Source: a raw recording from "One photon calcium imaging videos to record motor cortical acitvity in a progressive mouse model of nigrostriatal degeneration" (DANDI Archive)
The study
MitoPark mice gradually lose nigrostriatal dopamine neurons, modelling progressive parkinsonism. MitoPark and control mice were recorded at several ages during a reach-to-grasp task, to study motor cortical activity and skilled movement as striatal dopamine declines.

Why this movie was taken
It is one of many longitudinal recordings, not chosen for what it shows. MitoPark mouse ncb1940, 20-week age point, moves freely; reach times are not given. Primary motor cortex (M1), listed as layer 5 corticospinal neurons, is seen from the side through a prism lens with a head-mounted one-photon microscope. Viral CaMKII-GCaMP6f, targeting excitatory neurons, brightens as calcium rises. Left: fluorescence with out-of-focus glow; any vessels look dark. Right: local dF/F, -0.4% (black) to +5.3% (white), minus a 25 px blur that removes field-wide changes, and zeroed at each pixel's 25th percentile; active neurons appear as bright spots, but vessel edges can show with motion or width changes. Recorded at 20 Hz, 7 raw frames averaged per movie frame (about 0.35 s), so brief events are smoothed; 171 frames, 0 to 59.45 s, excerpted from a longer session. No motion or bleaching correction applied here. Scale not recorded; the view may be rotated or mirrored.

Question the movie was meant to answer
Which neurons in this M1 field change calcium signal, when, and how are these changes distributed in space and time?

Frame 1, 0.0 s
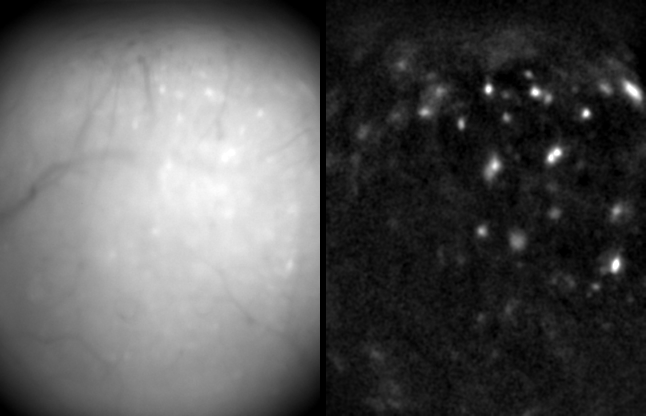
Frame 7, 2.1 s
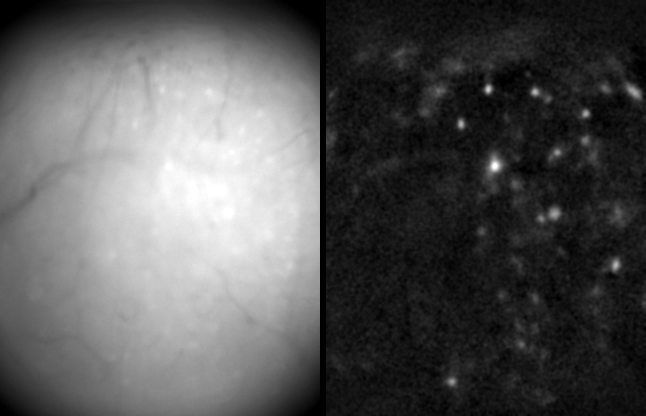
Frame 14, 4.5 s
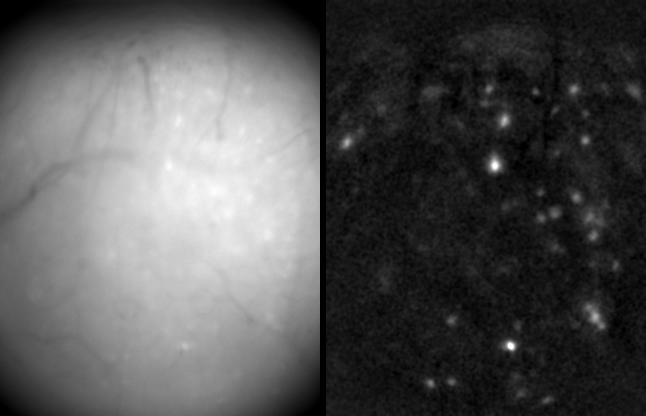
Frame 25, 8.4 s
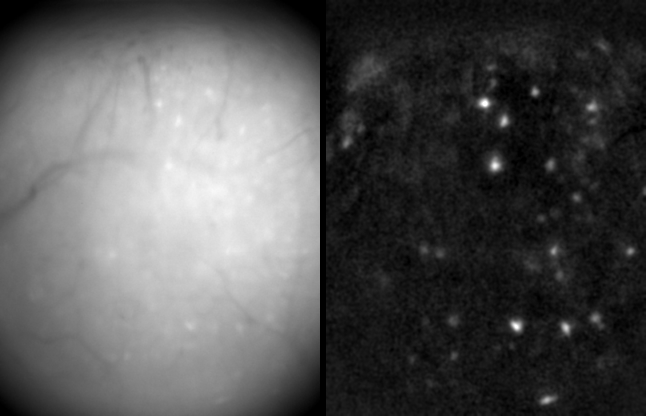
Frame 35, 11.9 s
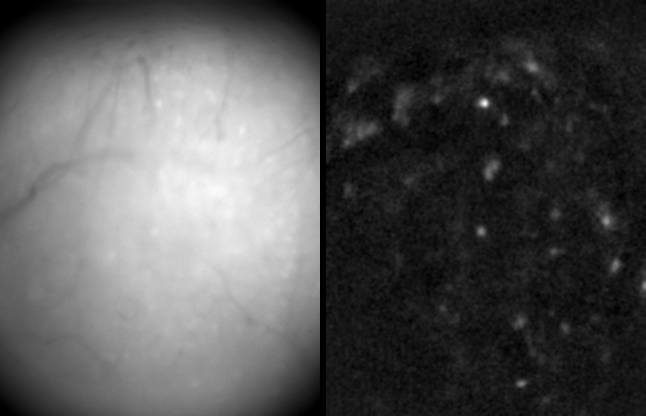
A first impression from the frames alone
The final 11 s reuses opening cells, but their original co-activity is spread out in time. The notes report a partial return of the opening ensemble at 49–52 s. The sheets suggest the reuse is wider. Sources at matching positions return at different times: the flank-side cell and one member of the touching pair at 48.6–49.0 s, the small upper cell at 50.7 s, the cell beside the fine vessel at 52.5–52.8 s and again as the brightest at 59.5 s, and another vessel-side cell at 56.0–59.5 s. These cells were lit together in the opening second. Inference: group membership may be kept while relative timing is loose, as expected if a slow state selects which cells can fire and fast inputs set when. Exact replay would instead preserve order.

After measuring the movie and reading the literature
Some motor-cortex cells light up together again
In one 60-second clip, 15 of 23 motor-cortex cells lit at the start brighten again in the last 12 seconds, against 52 of 227 other cells, but the clip starts after their first brightening, so it cannot show whether their timing changed.

What cannot be tested comes first. The reader's claim about loose timing needs the order in which cells first switched on, and the clip opens after that moment. Most opening cells are at peak or fading by frames 1-3, with decays of about 2-3 s in those fitted. Elsewhere, cells lit together commonly began up to 2-5 s apart from the moment viewed. The opening could hide a similar spread.

The return of the cells is real. Of 23 sources lit at the start, 15 brighten afresh in the last 12 s, against 52 of 227 others. This holds at nine threshold settings, against amplitude-matched cells, with close neighbours removed, and with labels permuted within amplitude strata while scanning windows (p=0.003). Shifting each cell's onsets never reproduced it in 500 trials. Run backwards, 12 of 26 cells active at 48-52 s had been lit at the start, against 21 of 224 others. Image shift, sharpness and cell-free background give no sign of motion or focus change.

Several results narrow it. Eight of the 23 stay silent. The opening set is not special: cells lit at 13-16 s recur in the last 12 s about as well (10/17 and 14/24). Whole-population correlations with whole-trace shifts were not significant. None of five other clips shows the same opening-to-end reuse.

The late timing is a core and a tail. Seven returners rise within 1.4 s and eight trail over the following seconds, a spread no different from that of all late-active cells. Peak order across the two episodes correlates weakly (rho 0.41, p=0.21, 11 cells), so neither kept nor scrambled order is shown.

Cause is inference. The likeliest is that the animal did something similar again and partly recruited the same co-tuned cells. A slow state gating which cells can fire is a fair rival, since the last epoch draws on more than one early group; without behaviour the two cannot be separated. Averaging seven frames blurs fast order but cannot make chosen cells return 48 s later; cutting the clip mid-event did create the apparent simultaneity.

The source paper, in the passages read, reports pairwise correlations and grasp-aligned clusters, not within-session ensemble recurrence. The nearest opened work describes cortical ensembles that recur with kept and lost members (PMC8376248). What remains is one instance in one mouse, with no bearing on dopamine loss.

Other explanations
1. Slow state sets membership, fast inputs set timing (the reader's idea), about 0.25. For: rises trail over frames 149-170 in 8/15; a check's similarity matrix has blocks (about 0-22, 23-47, 47-60 s); the last 12 s draws on both the opening and the 13-16 s cells, and mid-clip sets do not recur, as an epoch-wide state would give. Against: 7/15 rise within 1.4 s; spread is no different from late-active cells at large; opening order not recorded; two bouts of similar behaviour predict the same blocks. Missing test: behaviour or pupil/movement record, full session.
2. Chance overlap of sparse cells, about 0.1. For: the epochs were first picked by eye; whole-trace-shift population correlations not significant. Against: 0 of 500 onset shuffles with window scan; p=0.003 with labels permuted within amplitude strata and window scan.
3. Artefact (plane shift, motion, vessel edges, glow, neighbour crosstalk), about 0.05. Against: sub-half-pixel shifts, stable sharpness, dissimilar cell-free background, and the effect survives upper-field comparison and 14 px thinning.
4. Replay with order kept: cannot be tested. Among 11 cells opening and late peak ranks correlate weakly (rho 0.41, p=0.21), with the opening left-truncated; neither preserved nor scrambled order is shown.

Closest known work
Nearest opened: PMC8376248 (passages): recurring ensembles in mouse visual cortex L2/3, most members kept over weeks, some lost, temporal sequences persisting by seqNMF. Same: partial membership recurrence. Differs: area, layer, two-photon, weeks. Left as new: only an instance, within one minute, in deep M1 of one freely moving MitoPark mouse.
- PMC13252005 (opened passages, source paper): same recordings; pairwise correlations and grasp-aligned clusters, no within-session membership-versus-lag test found.
- PMC10406814 (opened passages): human temporal-cortex backbone sequences with rigid (68%) and flexible (16%) units. Same: stable and flexible timing within one group. Differs: single-unit spikes, many repeats.
- PMC5472789 (opened passages): rat L5b reaching neurons; timing to movement tightens with learning and depends on dopamine in M1. Differs: spikes, learning, movement-aligned.
- PMC6757377 (opened passages): corticospinal cells form functional ensembles by spinal target, in slices. Differs: no behaviour, no recurrence test.
- PMC4575076 (abstract only): motor cortex ensemble reactivation in sleep.

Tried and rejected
- First ROI sets (197-208 sources) missed two bright, often-active cells because noise was estimated from their own trace; 7/18 vs 37/190 (p=0.058). Replaced before the main tests; the result became stronger, so it depends partly on detecting those cells.
- Population-vector correlation with whole-trace circular shifts: p=0.55, p=0.998. With the opening held fixed and only the rest shifted, 0 of 1,000 for the last window and p=0.001 for the maximum. The opening vs 50 s pair is the highest of the far 3.1 s bin pairs (r=0.21).
- Matched-template lag: many opening traces are only decays, so best lag is poorly defined.
- Co-onset window pairs sharing members: 11 shared at f36 and f167 in main (0 of 200 shuffles), with image shifts of 0.36-0.38 px there. The 50 shared in the same animal's 16-week movie (f97, f167) coincide with 0.47-0.67 px shifts and look like motion; not used.
- Uniqueness of the opening set: rejected.
- Left-panel agreement (r 0.99-1.00) is not independent: both panels come from the same pixels.
- Averaging, projection, excerpting: 7-frame averaging (0.35 s) blurs onset order within the core and can merge fast sequences but cannot create recurrence 48 s apart. The per-pixel 25th-percentile zero and 25 px blur subtraction set amplitudes and remove field-wide change; they are fixed in time or local and cannot make selected spots return, though cells on most of the time are under-measured. The prism view and one-photon glow can overlay cells, so a source may be more than one neuron. Excerpting DID produce the apparent simultaneity problem: the clip starts mid-event.

